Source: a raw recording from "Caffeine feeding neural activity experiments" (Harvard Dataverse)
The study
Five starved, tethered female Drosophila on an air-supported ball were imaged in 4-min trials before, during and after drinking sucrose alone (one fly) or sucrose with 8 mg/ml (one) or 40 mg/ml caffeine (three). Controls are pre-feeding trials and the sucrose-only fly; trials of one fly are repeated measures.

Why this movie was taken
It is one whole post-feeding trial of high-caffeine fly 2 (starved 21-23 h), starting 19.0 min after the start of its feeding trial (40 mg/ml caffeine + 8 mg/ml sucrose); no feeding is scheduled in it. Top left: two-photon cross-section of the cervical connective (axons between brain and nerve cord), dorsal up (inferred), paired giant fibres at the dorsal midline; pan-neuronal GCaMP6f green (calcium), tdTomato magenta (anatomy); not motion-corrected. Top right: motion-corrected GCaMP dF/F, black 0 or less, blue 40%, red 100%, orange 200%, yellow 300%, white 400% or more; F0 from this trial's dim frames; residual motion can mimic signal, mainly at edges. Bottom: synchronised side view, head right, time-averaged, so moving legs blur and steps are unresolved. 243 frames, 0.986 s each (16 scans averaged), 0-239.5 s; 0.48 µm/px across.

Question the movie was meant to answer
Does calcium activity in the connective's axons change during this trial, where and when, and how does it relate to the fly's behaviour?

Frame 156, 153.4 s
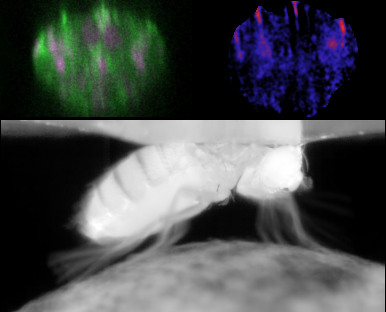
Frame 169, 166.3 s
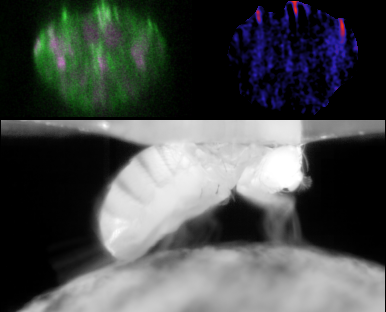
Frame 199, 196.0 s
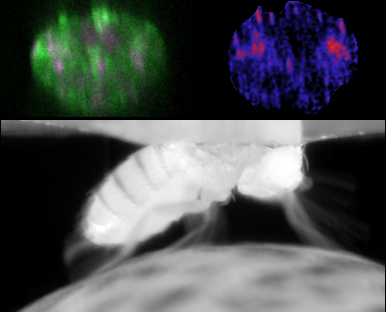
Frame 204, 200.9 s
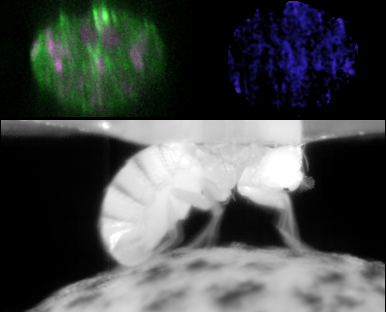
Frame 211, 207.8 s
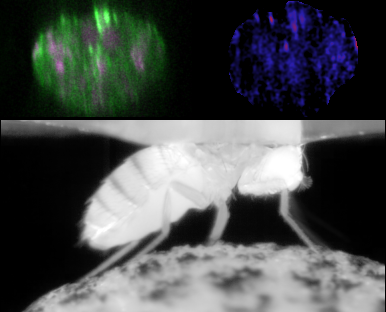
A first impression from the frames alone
A mirrored pair of lateral axon tracts begins flaring only in the last third of the trial. Seen: two interior patches flare at 153.4, 163.3, 168.2, 180.1, 193-196, 210-215, 226-229 and 238.5 s and empty within 1-2 s, as when the legs are planted at 196.9-197.9 s. Similar-looking walking and abdominal extension before about 148 s recruited no such pair (for example 5.9, 19.8 and 61.4 s). Measured in earlier notes: GCaMP6f there rises about 10-50% over 75-100 s while tdTomato stays within about 8%. Inference: a movement-linked descending or ascending population is newly recruited, or its response gain grows within minutes. The sucrose-only fly also shows movement-linked lateral rises, so the late onset is the unusual part, not the existence of the rises.

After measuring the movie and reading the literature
Paired nerve-tract flashes appear late in one trial
In one fly, about 21.5 minutes after the start of its high-caffeine feeding trial, a mirrored pair of spots deep in the neck nerve bundle began flashing for a second or two (eight episodes), usually when the hind legs swept out behind the body; whether the nerve fibres changed or the fly simply began a new movement could not be settled.

What could not be tested comes first. Leg movements are averaged over a second, so early and late movements could not be strictly matched; hind-leg movement was not measured in the other movies; and no pre-feeding or later trial of this fly was available. Cause and cell type therefore stay open.

The flares themselves are real. Two mirrored interior patches in the neck connective brighten for one to two seconds in eight episodes between 152 and 239 s. In raw green, 5 of 7 event frames rise by 17-59% on both sides while tdTomato moves by less than 10%. After non-rigid registration, 13 of the last 93 frames pass a threshold that 0 of the first 150 do, and tdTomato never does. The event map favours late frames, but an unsupervised decomposition also finds the pair. Fluctuation doubles in the patches and not in middle, ventral or dorsal-midline connective; the lateral edges also grow. One-second averaging could smear motion, but would affect both colours.

At the same relative place, 0 of 5 other movies flare. Paired flares nearer the margin are common, including in the sucrose fly, so a displaced counterpart is possible.

The first reader's early comparisons were not fair: hind legs stayed under the body until about 97 s. In the better window, 97-148 s, 0 of 8 hind-leg bouts carry a flare, against 8 of 12 later (p 0.004, optimistic because bouts are serial). That favours a change in coupling. Against it, 4 of 12 late bouts have none. Hind-leg excursion with fast ball motion occurred in only 2 early frames (0 flares) against 14 late (6 flares). Nearest-frame matching fails even within the late period (2 of 13, against 0 of 13 early). Models trained on late frames barely predict any flare in the early window, so their failure there says little. The clearest early bout looks like a sweep up the abdomen, later ones are lower and rearward. A new motor act is the likelier reading, about 50%, against 30% for changed coupling.

Patch activity leads the hind-leg measure by about one frame and follows ball motion by one, which argues against pure feedback from that leg but does not identify direction.

The nearest paper opened is the source, PMC9411199: walking-linked fluctuations, and whole-connective waves beyond 29 minutes. What is left as new is this paired site beginning within one trial of one fly. Descending dopaminergic neurons that burst with kicking but not rubbing show that selectivity for a type of leg movement is ordinary. Leg tracking at the original 80 frames per second would decide.

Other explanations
1. New motor act, no change in the axons (about 50%). For: hind-leg excursions emerge only at about 97 s and change form; hind leg plus fast ball is 2 early frames against 14 late. Against: 0 of 8 earlier hind-leg bouts flare.
2. Focus or field drift making the bundles visible only late (about 8%). For: shifts of several px and lower tdTomato similarity before 75 s. Against: stable picture from about 98 s (0.994-0.996) with no flare above 0.6 until 152.8 s. Axons running through the imaging plane makes this less likely (established anatomy).
3. Motion, blur or F0 artefact (about 3%). Against: tdTomato flat, survives non-rigid registration, present in raw green.
4. Early stage of caffeine toxicity, as a cause of either 1 or a coupling change (about 20%, overlapping). For: high dose, about 22 min. Against: absent in caffeine fly 3 at 19 min, local and movement-linked, untested against this fly's other trials.
5. Calcium released from stores by caffeine. Against: mirrored, 1-2 s, movement-linked flares suggest spiking (inference); not excluded for the slow rise.

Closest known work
Nearest opened: PMC9411199 (passages): same data; reports movement-linked fluctuations and late waves. Left as new: a paired lateral site whose flares begin within one trial, before the wave period, in one fly.
PMC9605690 Aymanns 2022 (passages): same cross-section; walk-encoding descending axons spread through the dorsal connective, head-grooming ones in a lateral and a medial-ventral pair; odour context does not change recruitment. Differs: sparse descending labelling, no drug, no onset over minutes in the passages read.
PMC10076225 Chen 2023 (passages): ascending axons encode behavioural state more than single-leg movement; no emergence over a trial in the passages read.
PMC4393157 Tschida and Bhandawat 2015 (passages): descending dopaminergic neurons burst in only a subset of leg movements, kicking but not rubbing. Precedent for the new-motor-act rival; differs in method, and bursts follow movement onset.
PMC11186778 Braun 2024 (search result only): command-like descending neurons recruit others.

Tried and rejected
Rigid and non-rigid registration on tdTomato (patches survive). Clipping or F0 as the cause (raw green agrees in 5 of 7 frames). A patch-specific slow rise (not specific). Gain growth of the whole connective (mid, ventral, dorsal midline do not grow, though lateral edges do). Equivalence of early walking (hind legs differ). Same place in other movies (absent). Nearest-frame matching and movement models (too coarse to decide). Literature searches found no match. Projection, averaging and excerpting: one optical plane, no projection; 16-scan averaging, 3x3 binning and smoothing can smear motion but would hit tdTomato too, and the whole trial was used. No calls remained for measuring hind legs in the other movies.

